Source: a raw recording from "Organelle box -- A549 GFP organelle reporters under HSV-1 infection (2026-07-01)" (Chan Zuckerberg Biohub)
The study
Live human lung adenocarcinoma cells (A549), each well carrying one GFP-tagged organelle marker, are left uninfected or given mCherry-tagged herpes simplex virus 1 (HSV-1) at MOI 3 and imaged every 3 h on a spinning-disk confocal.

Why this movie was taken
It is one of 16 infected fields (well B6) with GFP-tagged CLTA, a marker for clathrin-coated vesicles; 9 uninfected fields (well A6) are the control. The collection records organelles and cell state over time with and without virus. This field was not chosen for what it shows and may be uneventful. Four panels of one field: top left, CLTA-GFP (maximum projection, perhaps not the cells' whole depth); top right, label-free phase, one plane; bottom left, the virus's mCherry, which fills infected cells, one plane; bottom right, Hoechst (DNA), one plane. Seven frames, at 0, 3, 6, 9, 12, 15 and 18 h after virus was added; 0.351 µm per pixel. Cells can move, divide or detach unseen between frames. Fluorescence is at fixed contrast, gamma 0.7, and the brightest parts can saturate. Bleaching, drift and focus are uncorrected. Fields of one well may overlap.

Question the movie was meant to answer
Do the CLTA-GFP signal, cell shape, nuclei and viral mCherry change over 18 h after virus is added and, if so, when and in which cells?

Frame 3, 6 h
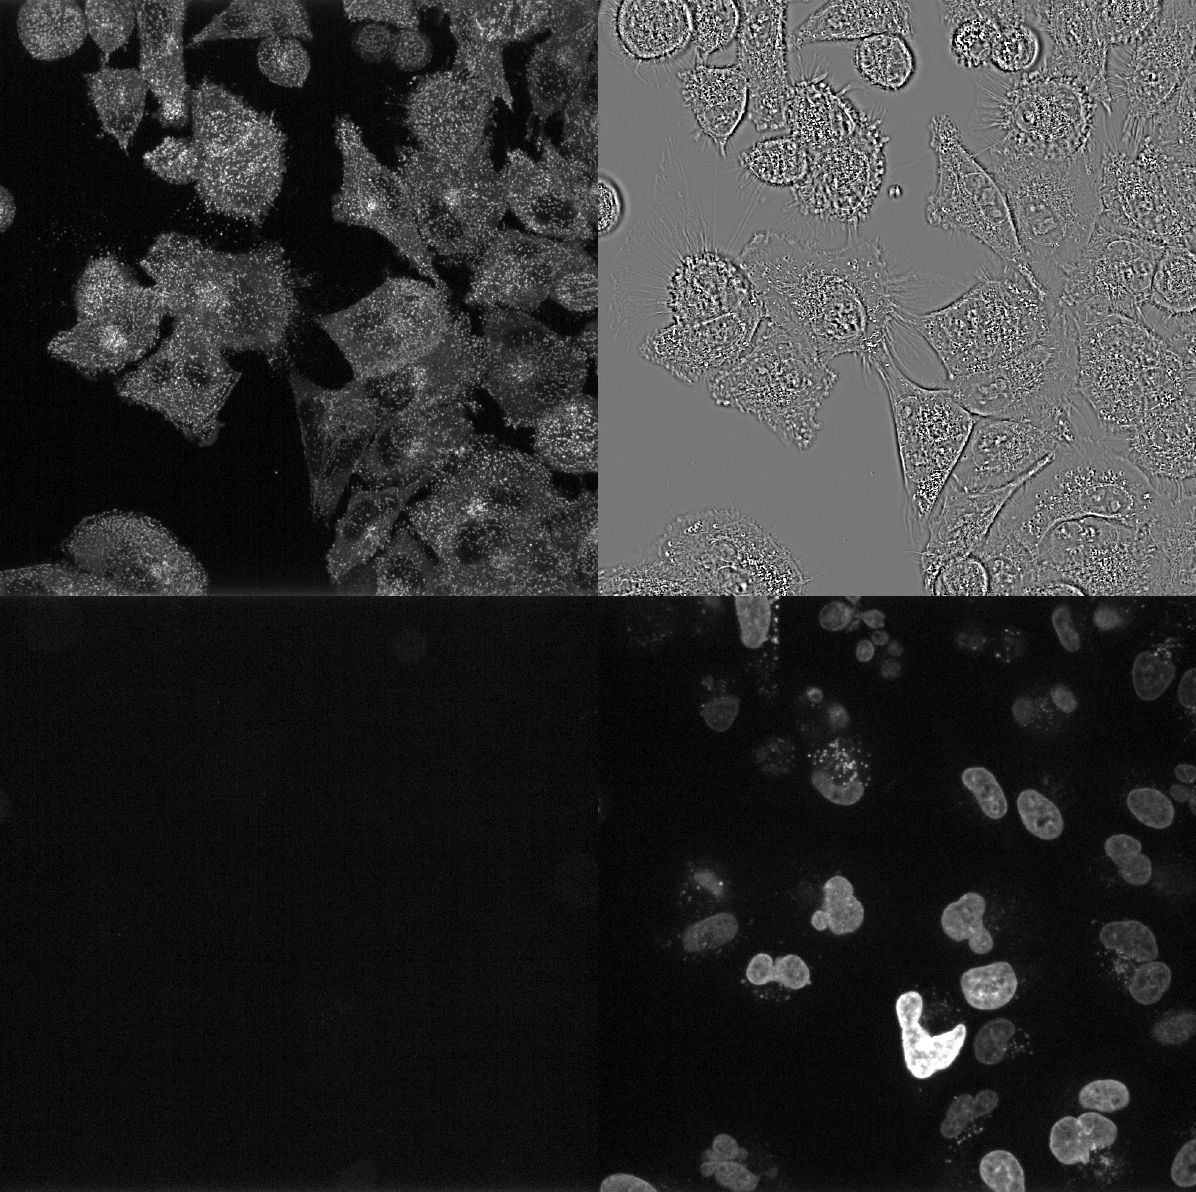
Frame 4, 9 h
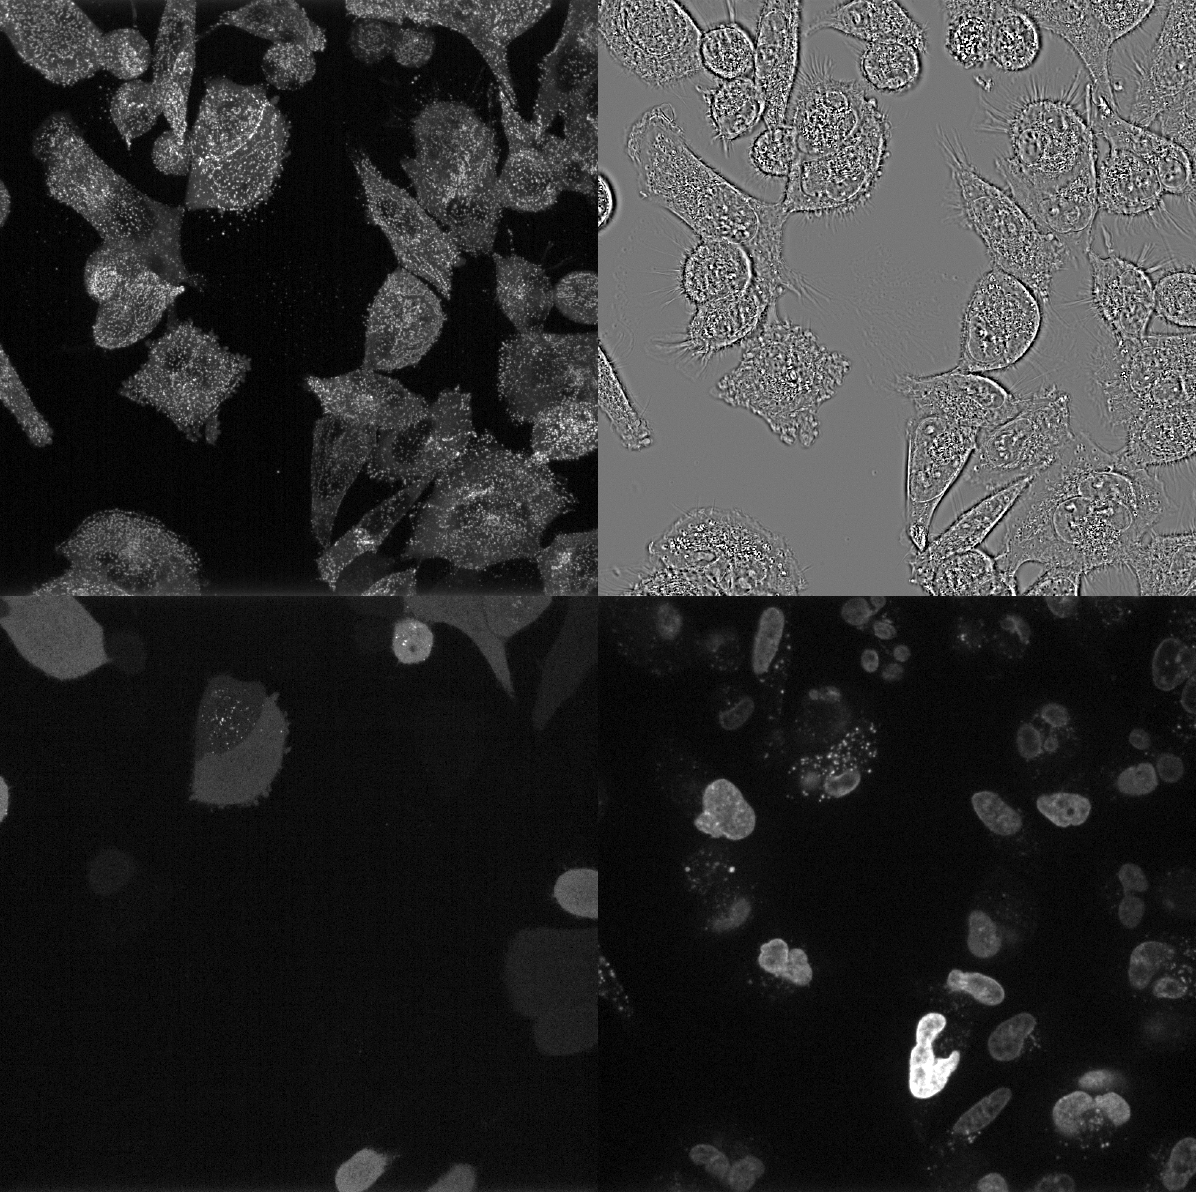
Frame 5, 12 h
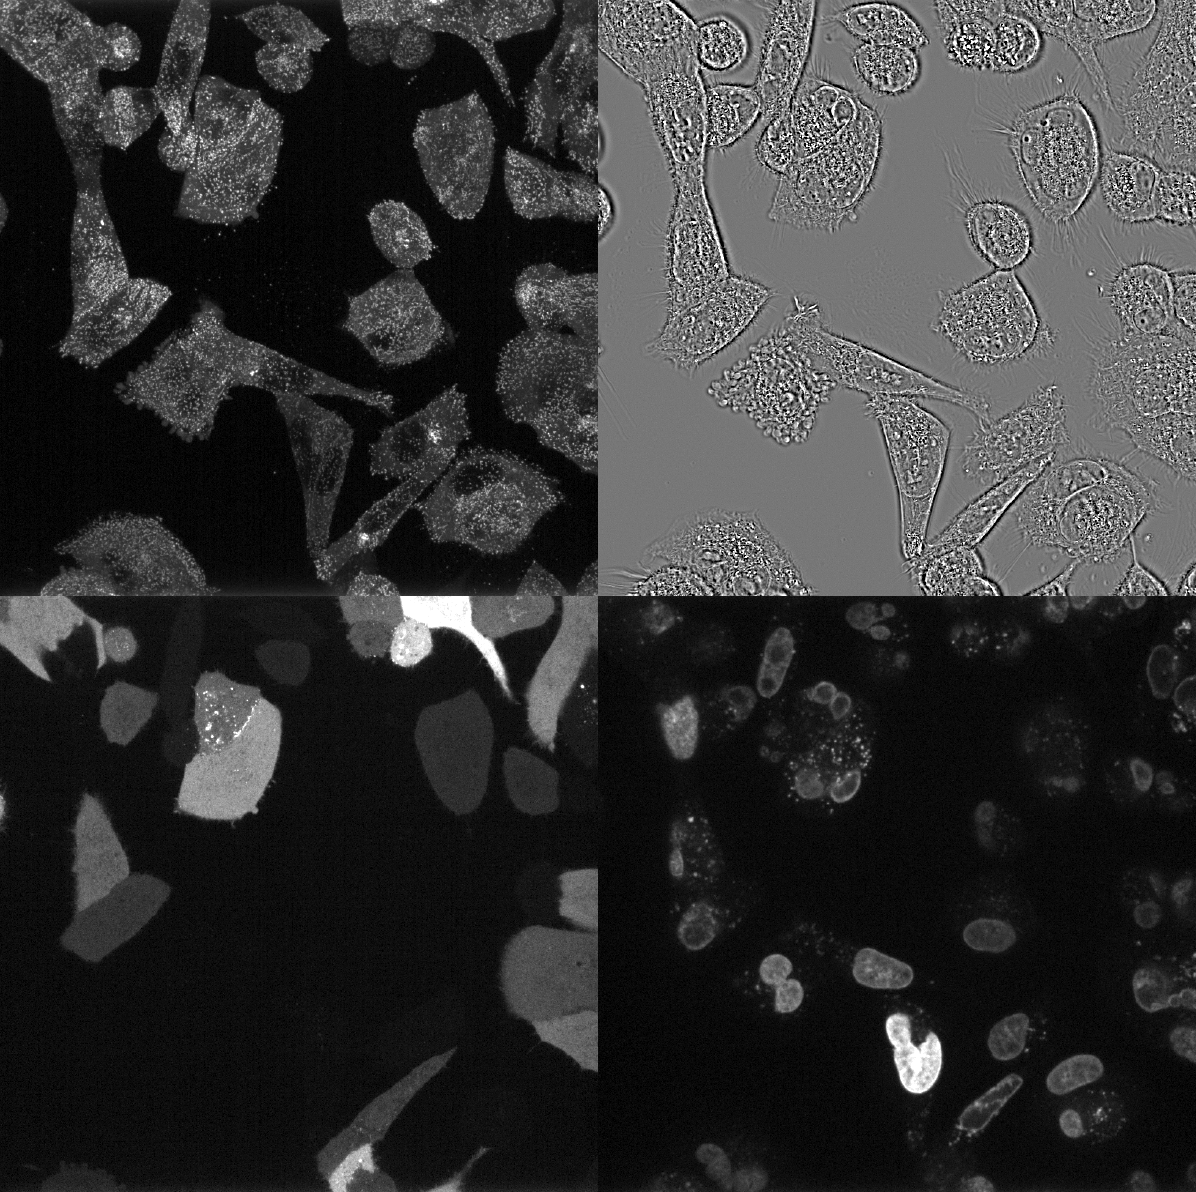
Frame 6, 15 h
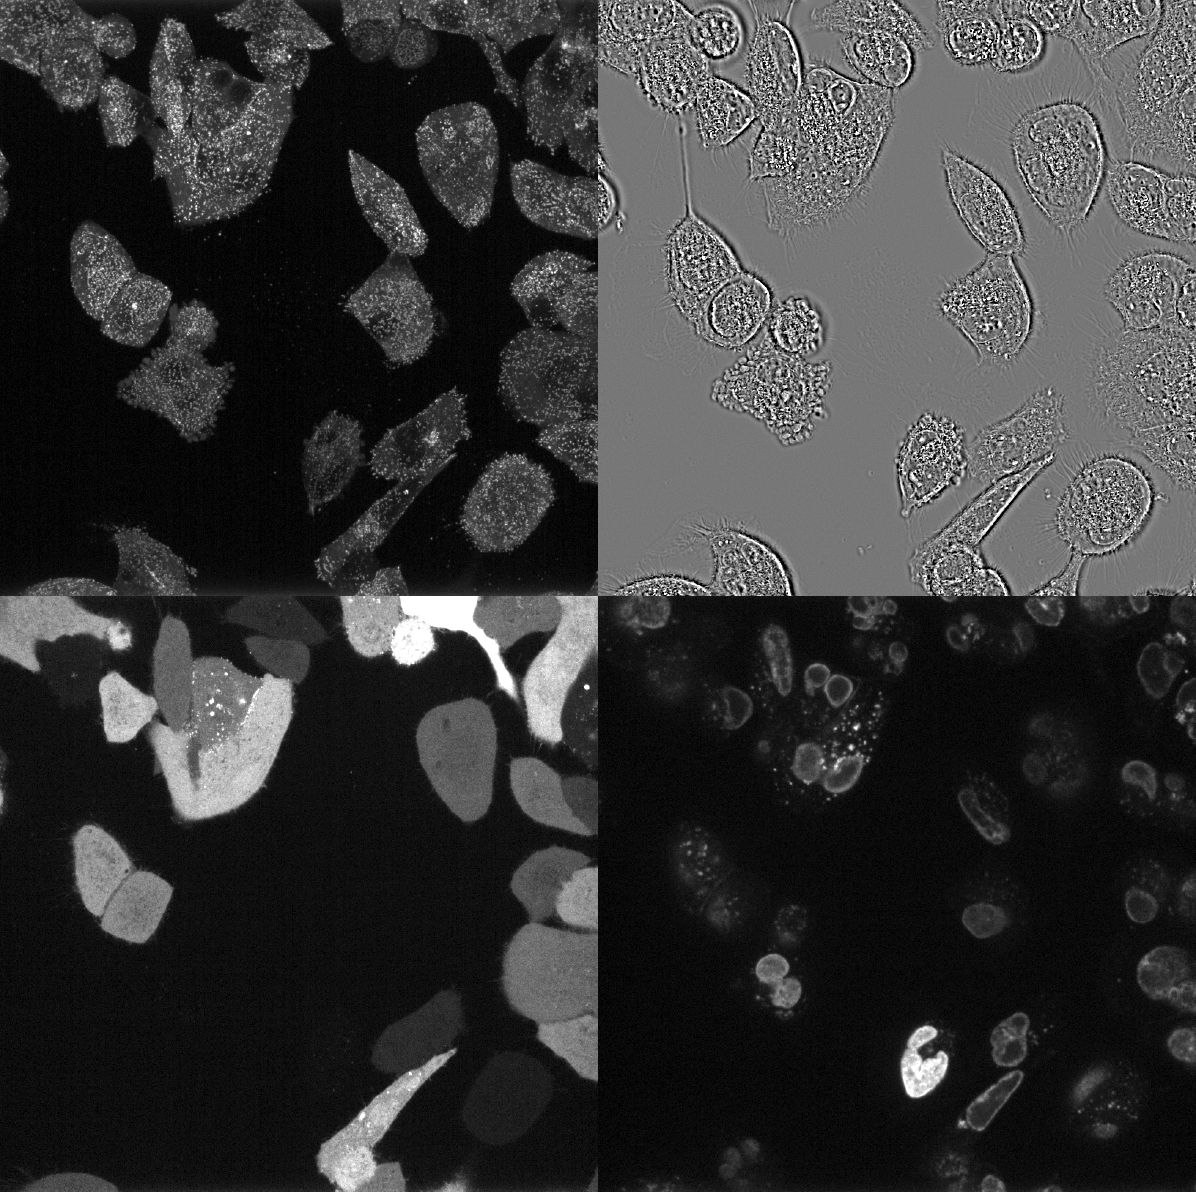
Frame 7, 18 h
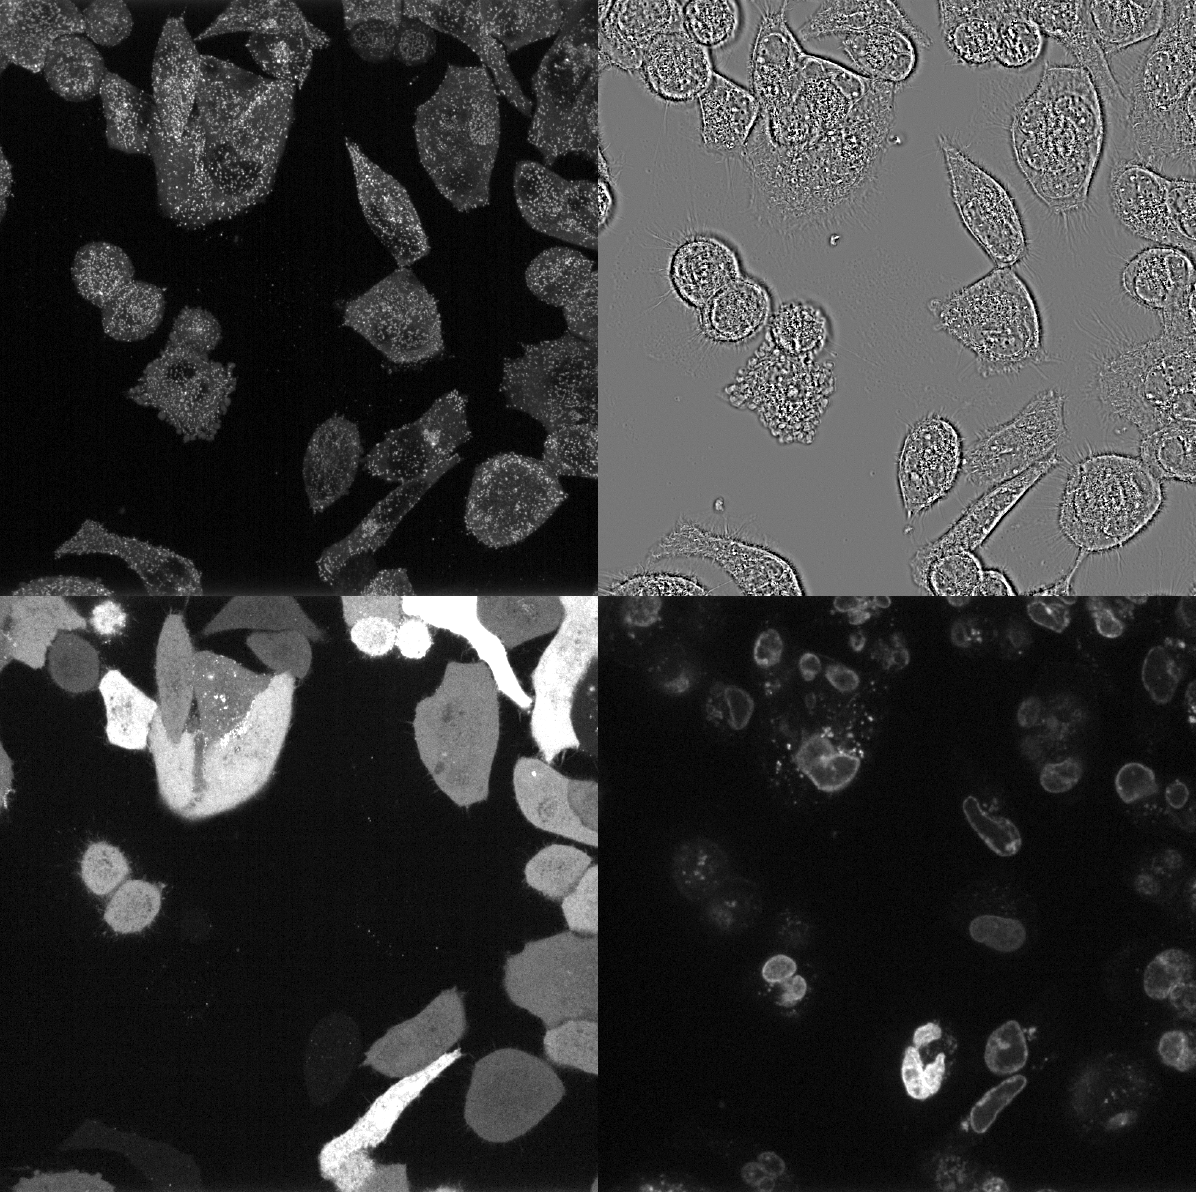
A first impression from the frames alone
MCherry collects in bright puncta in a dim infected cell and along its contact with a brighter neighbour. Frames: the dim cell has small mCherry puncta at 9 h. They are brighter and larger by 12 h, when bright puncta also line the shared border, and they persist to 18 h. The brighter partner is mostly diffuse. Hoechst specks lie in roughly the same region from the first hours, before any mCherry. Inference: acid-tolerant mCherry may build up in pre-existing endolysosomes by autophagy, or reach them by uptake from the neighbour. Viral assembly sites are less likely because the reporter is described as filling cells.

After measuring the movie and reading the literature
Some herpes-infected cells show red dots
In roughly one in ten to one in five of the herpes-infected cells measured, the red viral marker gathers in small dots as well as filling the cell, and in one pair it also forms a bright line at the contact between two cells; whether the dots are virus particles, lysosomes or clumps of red protein is not tested here.

First what could not be tested: nothing in these movies identifies the dots. Capsid and lysosome stains and the reporter's construct are missing, and the nuclear test came out against a virus reading in the very cell of this finding.

Seen. In the dim cell, 29, 28, 23 and 16 interior mCherry dots are present at 9, 12, 15 and 18 h, with none at 6 h. At 12 h a beaded line marks its contact with the brighter neighbour, brighter than the bright side in 9 of 9 rows and than both cells' sum in 8 of 10; at 15 h it beats the bright side in 7 of 7 but, saturated, the sum in 1 of 7. At 18 h the line is seen by eye only. The first reader's Hoechst specks lie mainly in the partner, and only 2-4 of 33-50 dots per frame touch one.

The dots recur. In four infected fields of one well, 6 of 31, 8 of 67, 10 of 87 and 10 of 96 measured cells have them at 9 to 18 h. Two of two uninfected fields lack them. The bright contact line is clear in one pair only, and its repetition is untested.

Untested: what the dots are. Virus-associated mCherry is my leading reading at about 40%. In punctate cells other than this one, 32 of 40 dots at 9 h lie in nuclei against about 22 expected, and one cell has 39 of 40 there at 18 h; lysosomes should not do that. HSV-1 particles are known to gather at cell contacts. But in this cell dots are below nuclear chance in 4 of 4 frames (5/29 against 42% at 9 h), the pooled excess vanishes at 9 and 12 h, and no move from nucleus to edge is supported: near-edge density is flat, and an edge result I first reported was not reproduced by a stricter test. Lysosomal build-up, about 33%, fits the cytoplasmic dots here and a late Hoechst excess (z = 3.0). Aggregates, about 20%, remain open. Two kinds of dot may coexist. Transfer from the neighbour is unlikely as the source, since a punctate cell elsewhere lacks a brighter contact.

Could processing make this? mCherry is a single plane, so projection does not create the dots, and averaging or gamma does not make them appear in infected fields only. Downsizing and saturation flatten their shape and brightness. GFP is a projection, so its line on the same border (already at 9 h) may be a membrane fold, which may also add to the red line. Nothing is wider than one well.

Nearest paper opened: PMC10883806. Left as new is only a minority dotted pattern with a cell-filling reporter. Naming the construct and staining VP5 and LAMP1 would settle it.

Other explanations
Autophagic or lysosomal build-up of protease-resistant mCherry: about 0.33. For: the main cell's dots are cytoplasmic and some become large blobs by 12-18 h; Hoechst excess at dots at 18 h; RFP is known to persist in lysosomes (PMC9385206). Against: no overlap with Hoechst specks at 9-15 h; mCherry at Hoechst specks across infected fields is not above local controls (z from -2.2 to +1.8, 12 field-times), though these specks are not proven lysosomes; nuclear dots elsewhere. The dots may be of two kinds.
Protein aggregates, including nuclear ones without capsids: about 0.20. Not separable here; known for tagged VP26 (PMC3432071).
Transfer from the brighter neighbour: about 0.05 as the source. Against: a punctate cell in B_6_7 is free of a brighter contact at 15-18 h; the main cell's dots precede its line by 3 h. Not tested with labelled cells.
Optics or noise: about 0.02 for the dots. For the line a membrane fold may contribute: CLTA-GFP marks the border at 9 h, before the mCherry line, and peaks with it at 12 h. Puncta-GFP overlap is weak and unsteady (z 2.6, 1.3, 0.5, 2.9).

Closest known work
Nearest, opened: PMC10883806. HSV-1 with mRFP-VP26 or gM-pHluorin: virus particles gather as puncta and clusters at the periphery and along cell-cell contacts over hours. Same: punctate red label and a contact that brightens. Differs: defined capsid and envelope fusions, Vero and other cells, minute imaging. Left as new: only that a reporter described as cell-filling shows dots in a minority of A549 cells.
PMC3432071 (opened at passages): tagged VP26 forms nuclear aggregates depending on tag, cell type and time. Same: nuclear foci. Differs: known fusions.
PMC9385206 (opened at passages): RFP resists lysosomal proteolysis and accumulates there. Supports the rival; not infection.
Search results only, not opened: PMC11406995, PMC12716837, PMC9655901, PMC5977213.

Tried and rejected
Withdrawn from my first version: (a) 'nucleus first, edge later'. The B_6_6 cell B edge counts (18/23 at 12 h) were not reproduced when rim spots had to exceed the cell's own interior level (0, 1, 1, 1 at 9-18 h), so they were mostly edge noise. (b) The main-cell edge excess at 18 h (p = 0.004) had the same weakness. (c) The early nuclear result came from cells picked by eye; over all punctate cells it is mixed.
Kept but limited: punctate cells have more near-edge spots than other infected cells at 9-18 h (p 0.003, 3e-5, 0.03, 0.002), and more rim spots at 12-18 h but not 9 h (p 0.22, 0.01, 0.05, 0.01); 37 of 86 non-punctate cells also pass 3 rim spots at 18 h.
Also rejected: dots tied to dim cells (diffuse level not different, p 0.41-0.85); first per-cell count (65 of 126), dominated by edge noise and merged cells; line profiles at 15-18 h, misplaced; automatic lit-border search, failed its positive control. Nuclear masks are Otsu and rough. No multiple-test correction; cells recur across frames and are not independent.

